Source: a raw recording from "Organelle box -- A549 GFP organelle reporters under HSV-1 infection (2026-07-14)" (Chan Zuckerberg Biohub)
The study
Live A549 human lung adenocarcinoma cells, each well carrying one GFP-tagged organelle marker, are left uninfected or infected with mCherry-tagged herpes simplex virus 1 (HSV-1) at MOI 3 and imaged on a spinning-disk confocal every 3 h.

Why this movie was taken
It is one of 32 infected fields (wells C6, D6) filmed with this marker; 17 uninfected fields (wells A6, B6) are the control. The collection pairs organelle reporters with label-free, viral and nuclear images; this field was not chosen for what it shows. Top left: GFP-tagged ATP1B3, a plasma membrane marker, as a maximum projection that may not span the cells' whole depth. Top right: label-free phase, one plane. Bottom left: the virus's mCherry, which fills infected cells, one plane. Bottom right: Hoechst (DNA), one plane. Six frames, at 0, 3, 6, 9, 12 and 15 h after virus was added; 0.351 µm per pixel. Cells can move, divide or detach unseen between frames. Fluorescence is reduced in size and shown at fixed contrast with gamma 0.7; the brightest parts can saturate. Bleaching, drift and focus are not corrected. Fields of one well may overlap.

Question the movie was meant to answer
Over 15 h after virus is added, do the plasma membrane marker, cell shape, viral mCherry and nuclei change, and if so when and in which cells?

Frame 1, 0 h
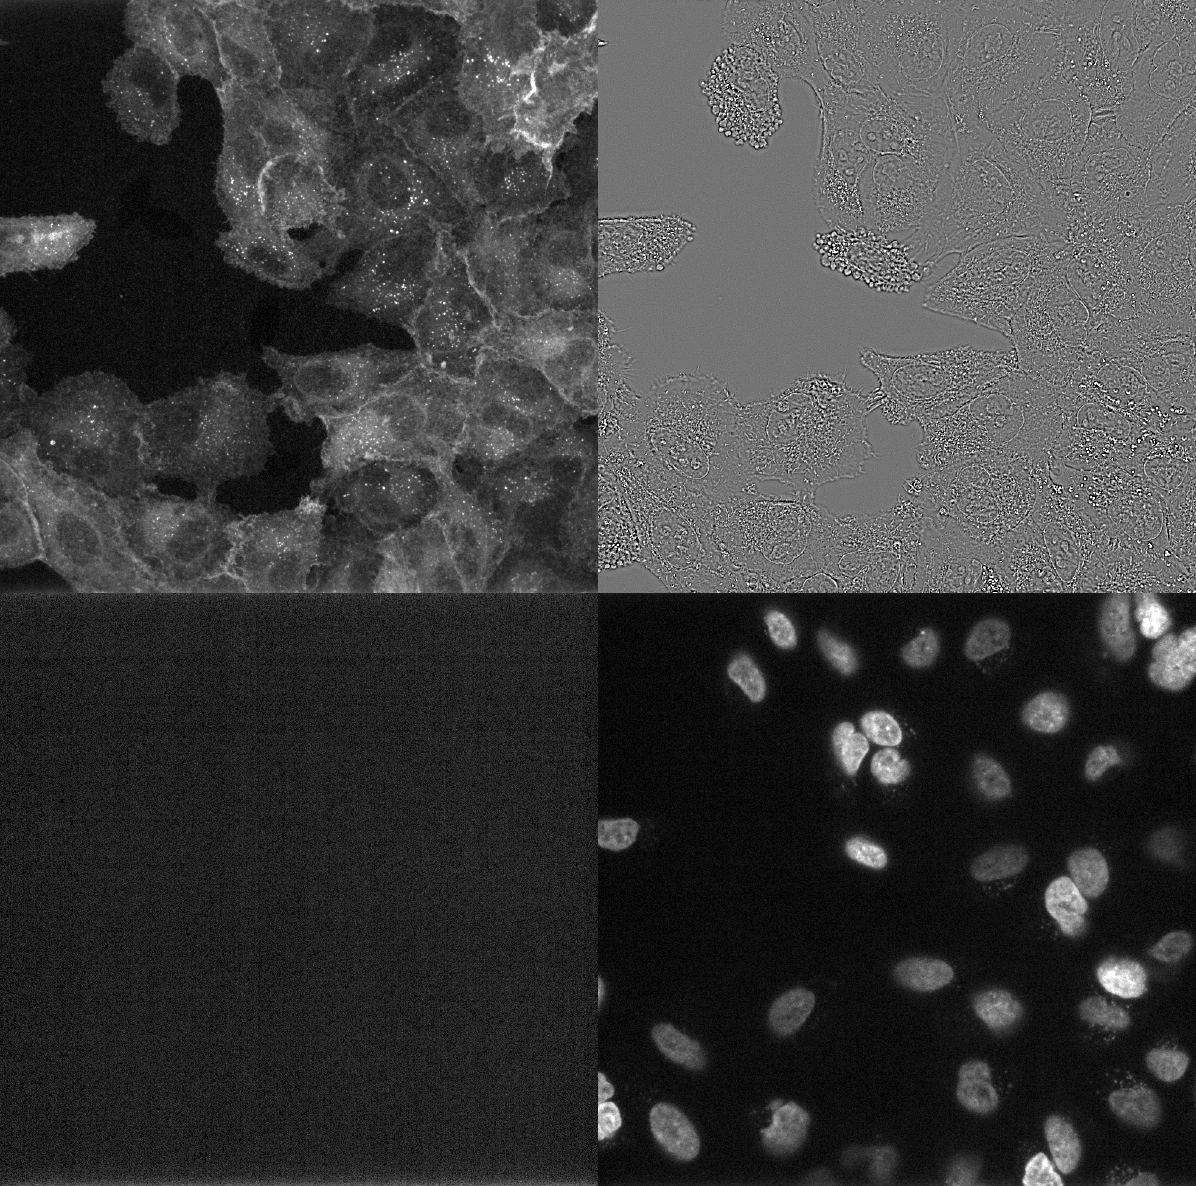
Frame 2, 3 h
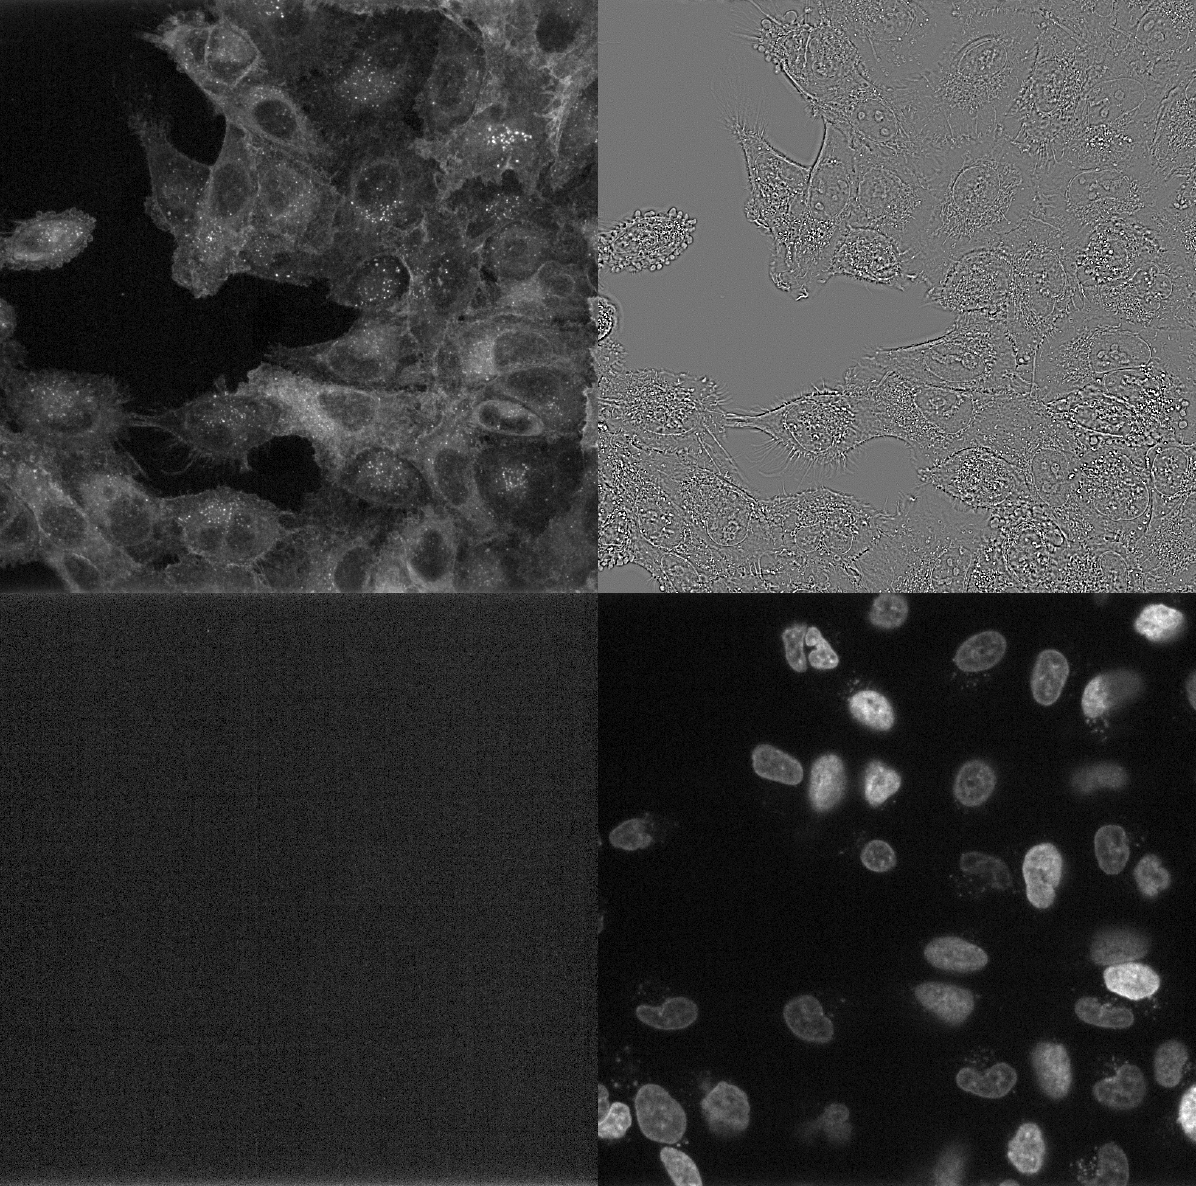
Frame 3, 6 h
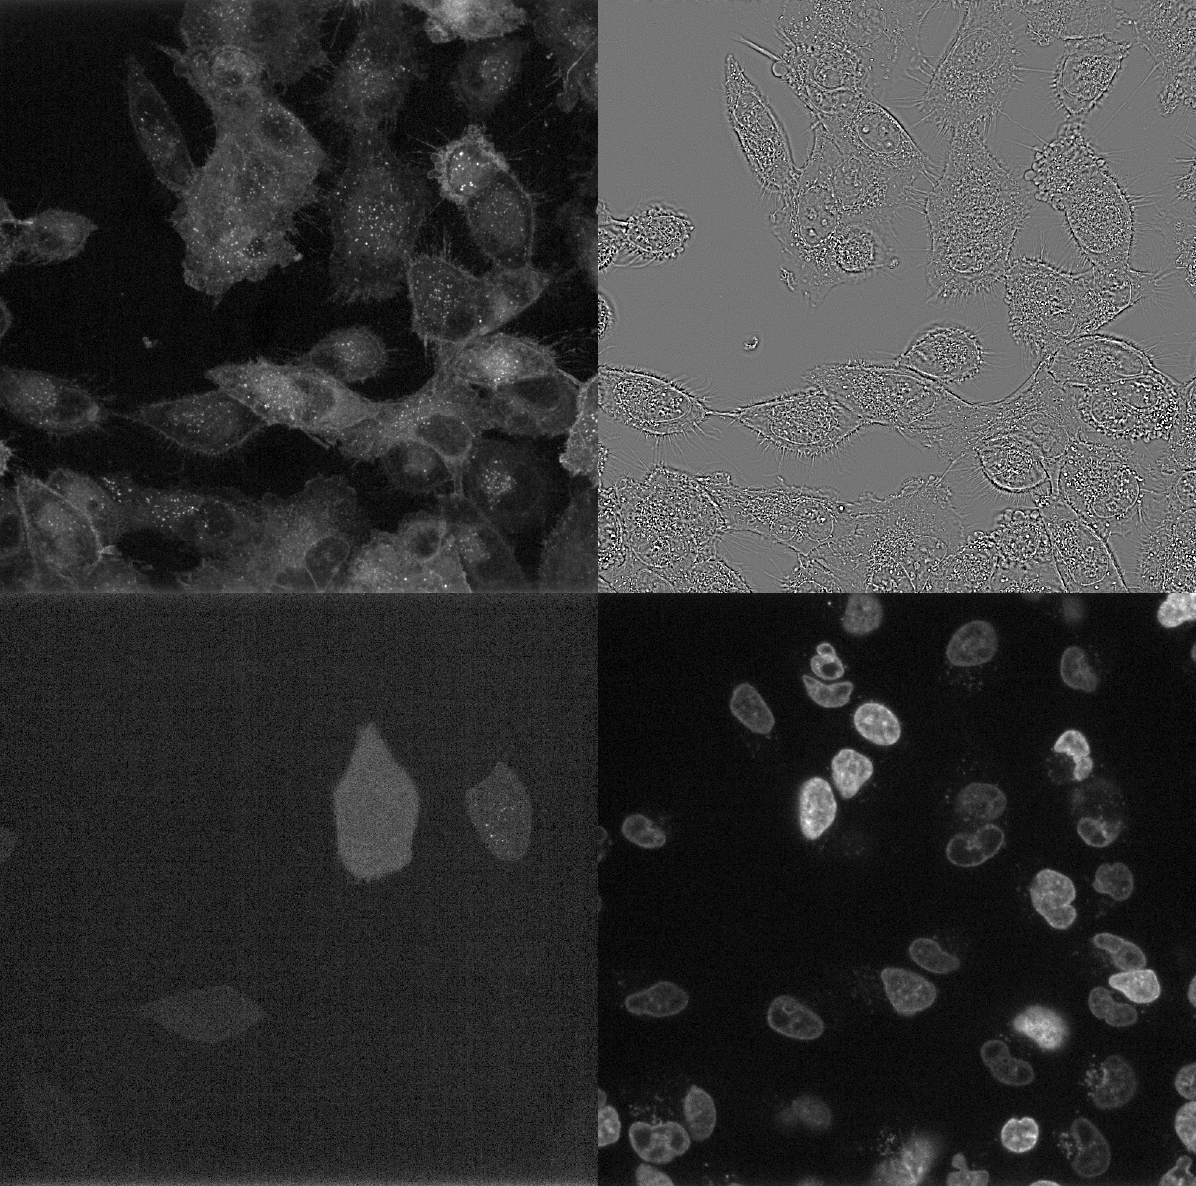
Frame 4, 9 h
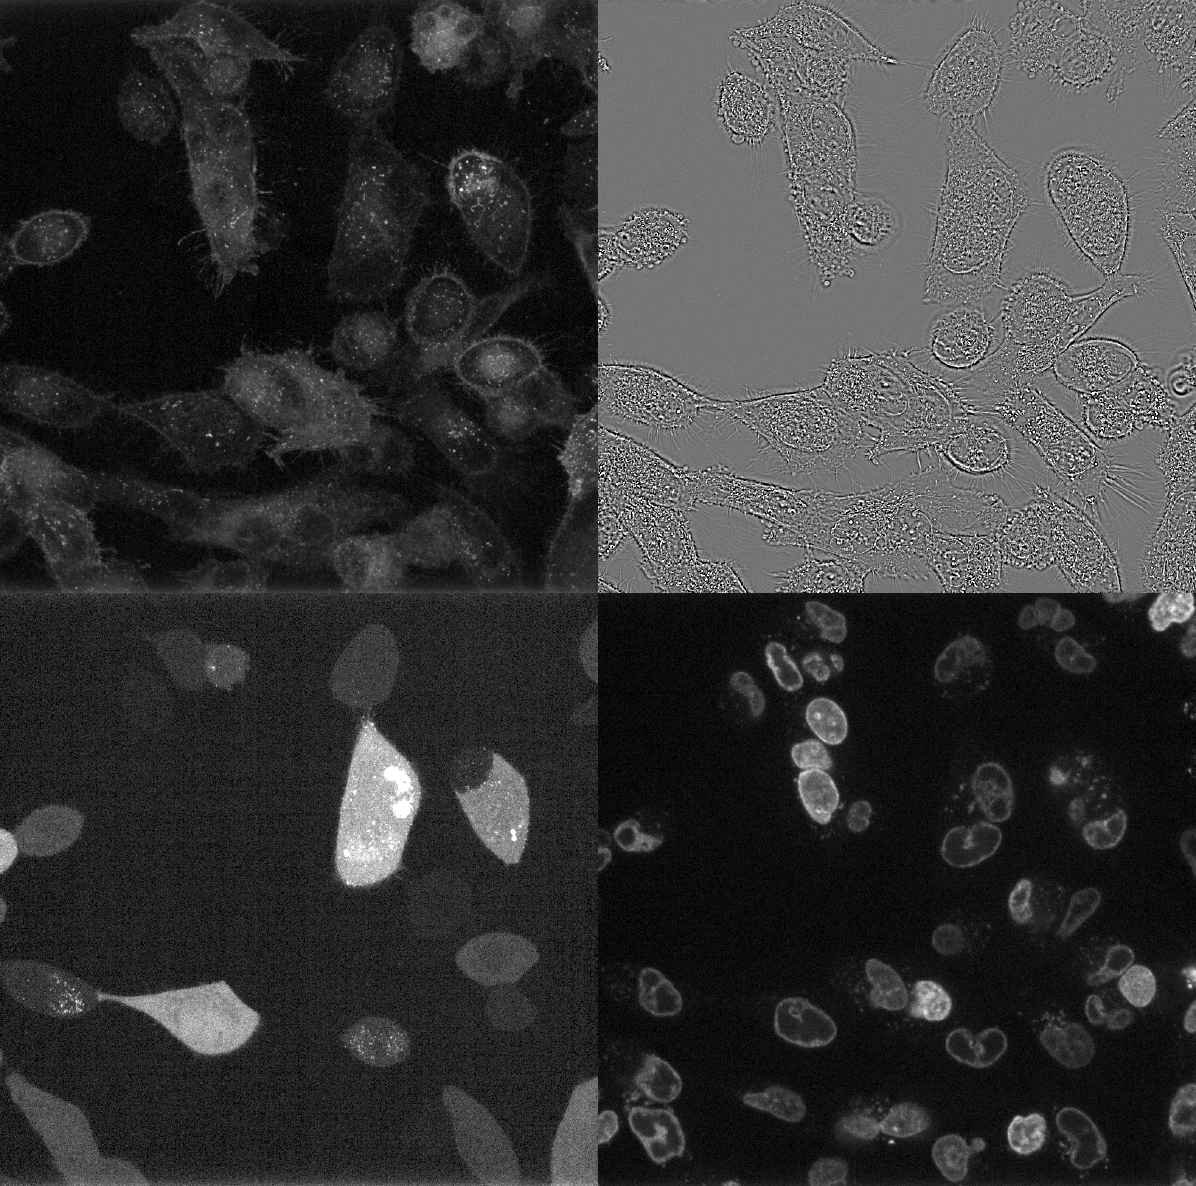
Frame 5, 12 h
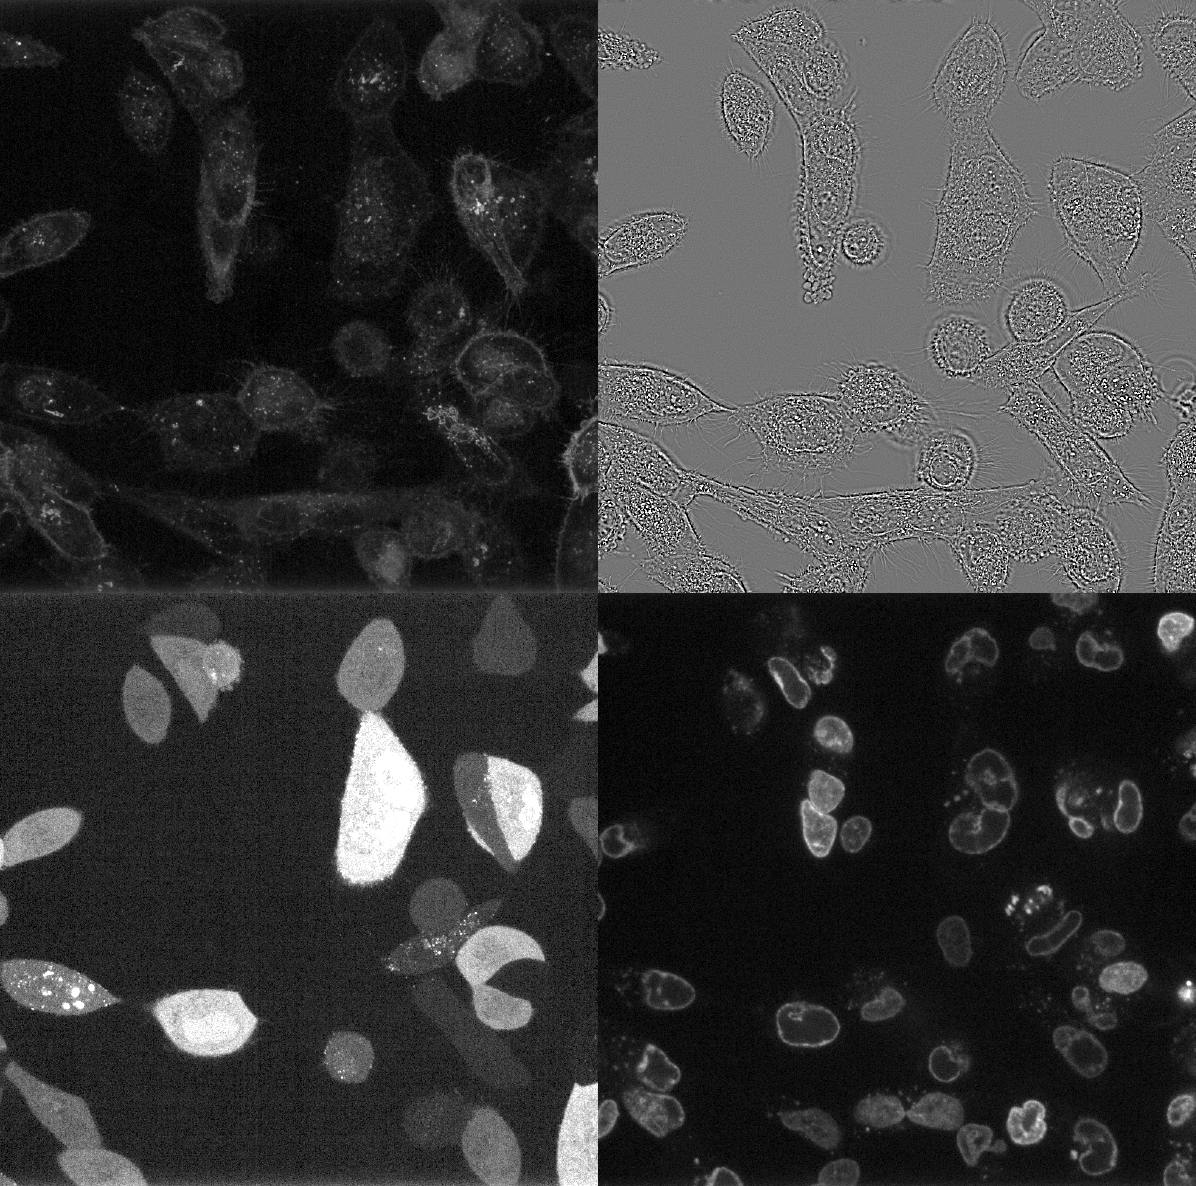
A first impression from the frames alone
Probable fusion comes at or before the first visible expression and marks the field's fastest, flattest expresser. Seen: separate single-nucleus cells at 3 h give way at 6 h to one evenly mCherry-filled cell with two touching nuclei, the brightest in the field, and it stays spread through 15 h while others round. Established: HSV fusion normally needs newly made surface glycoproteins. Inference: fusion this early could come from early glycoprotein expression, or from input virions bridging cells, and pooling genomes could cause the lead. The reverse order is also possible.

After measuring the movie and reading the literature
Early herpes-infected cells fuse with neighbours
In three tracked pairs of lung cells from three fields, a cell that had just begun to make a herpes virus's red protein merged with a less advanced neighbour between 3 and 9 hours, and the merged cell's signal then rose no faster than that of unmerged cells in the two fields where this was measured.

Two limits come first. Nothing was blocked, so the cause of fusion is untested; and the finding's headline order, fusion at or before first expression, goes against the measurements.

The fusion itself is real. In the main movie two A549 cells lie one above the other at 0 and 3 h, nuclei about 30 µm apart with a border between them. At 6 h both nuclei touch inside one outline evenly filled with viral mCherry, 80-86 grey with no step. Unfused neighbours measured the same way step from 52 to 134 and from 166 to 62.

The same happened in 2 of 3 other infected fields, giving 3 tracked pairs in 4 fields from 2 wells. D6_12 is the clearest: at 6 h the right cell alone has mCherry and much more GFP; at 9 h both signals are equal across the nuclei. mCherry is a single plane, so projection cannot explain it; GFP is projected and only supports it. C6_14's first expressers showed no such event. Two uninfected fields showed none, but lack a cytoplasmic filler.

Which comes first? The raw 3 h mCherry image of the main movie looks blank. With the camera's fixed pattern subtracted, the brightest patch in the field is the lower of the two cells (z about 5), while the upper is at background. In D6_3 the 3 h maximum also lies on one future partner, but near noise. So one partner leads in 3 of 3 pairs: clearly in D6_12, well in the main movie, weakly in D6_3. The main pair's leading nucleus is already dim and uneven at 3 h. I infer that the leader displays new viral glycoproteins and fuses with a laggard. Input virions bridging the cells is not excluded, but is less likely.

Fusion does not make a fast expresser. From 6 to 9 h the fused cell gains about 450 linearised units and a single cell about 420; in D6_3, 368 and 369. These are two comparisons only. Area per nucleus is like that of single cells. Of 4 interior mCherry objects segmented at 6 h, 2 were fused and 2 had one nucleus, so fusion is not needed for early expression. An automated nuclear-convergence count was too noisy to help.

The record mentions no fusion and no paper accompanies it. HSV-1 fusion is long known. The nearest paper opened, PMC5962101, found salubrinal-induced Vero fusion needs a window of about 4-8 h and ties it to structural protein synthesis. What is left is modest: live, drug-free pairs in A549 showing that the expressing partner comes first. A syncytial strain, unstated here, would make it ordinary. The practical point is that early bright HSV 'cells' may be fused pairs.

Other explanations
1. Input virions bridge cells (fusion from without). Against: pairs still separate at 3 h (main, D6_3) and 6 h (D6_12), and one partner expresses first. Not excluded without an inhibitor. About 6%.
2. Fusion speeds expression by pooling genomes. Against: rises match single cells in 2 of 2 fields measured, and expression precedes fusion. Volume pools as well. About 4% as the main cause of the lead.
3. Failed division or binucleate from the start. Against: a border at 0 h, nuclei about 30 µm apart, no mitosis seen, different GFP before merging in D6_12. About 2%.
4. Overlap of unfused cells with equal mCherry. Against: flat profiles in main and D6_3 (65-69 grey beside D6_3's puncta) where 2 of 2 unfused borders step. About 3%.
5. Mistracked nuclei over a 3 h gap. About 4%.
6. The faint 3 h signal is autofluorescence or camera pattern. Against: it was lower at 0 h in the same cell, after pattern subtraction. About 10% for main, 35% for D6_3; D6_12 at 6 h does not depend on this.
7. Projection, averaging or excerpting. mCherry, Hoechst and phase are single planes, so projection cannot make the flat mCherry profile; GFP is a maximum projection, so GFP levelling in D6_12 is supporting only. Three-hour gaps hide the moment of fusion; gamma and saturation affect brightness ranking.
8. Crowding. Automated nuclear convergence 8/177, 1/148, 3/152, 7/252 infected, 0/238, 2/240 control: weak, since C6_14 equals control and segmentation errors contribute.

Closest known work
PMC5962101 (opened), nearest. Wild-type HSV-1 rarely fuses Vero cells but does with salubrinal or syncytial gB/gK/UL20/UL24 variants. No fusion when salubrinal is removed before 4 h, 50% when removed at 6 h, maximal after 8 h; none when added at 8-10 h, once cells round up. Its authors tie this to the start of structural protein synthesis. Same: MOI 3 in the timing tests, and a window that broadly matches the 3-9 h events here. Different: drug-induced, Vero, endpoint counts, no tracking of partners. Left as new: in 3 live pairs without drug in A549, which partner expresses first, and an unchanged rise in 2 of 2 measured.
PMC10675736 (opened by passages): HSV-1 isolates differ in spontaneous syncytia at 24 h; fixed cells.
PMC10892784 (opened by passages): hyperfusogenic ANG gB; relevant to fusion from without.
PMC5676043, PMC6570482 (opened by passages): single-cell or live HSV-1 heterogeneity; no syncytium or binucleate hit.
PMC10374626, PMC7948757 (opened by word search): nothing relevant.
PMC7767094 (review, not opened).

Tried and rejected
- Fusion before first expression: rejected for D6_12 and, after pattern subtraction, for main; weak evidence in D6_3. The raw 3 h image had suggested no mCherry.
- Fusion speeds expression: rejected, slopes match.
- Fusion needed for early or bright expression: rejected. 2 of 4 interior objects segmented at 6 h have one nucleus, and single-nucleus cells come near the fused levels by 9 h.
- Fusion as the usual course: not supported; most mCherry-positive bodies at 9 h hold one nucleus by eye. No full census was made.
- Nuclear-convergence count: too noisy.
- C6_14 pair near (445,105): stays unfused, used as a border control.
- D6_3 at 6 h: the direct profile is not flat (64 to 88) because it crosses bright puncta; a parallel path is (63-69).
- Main single cell at 9 h in a check (47.9 grey) was mis-centred; replaced from a check (158.3).
- Ranking at 12-15 h: dropped, saturated.

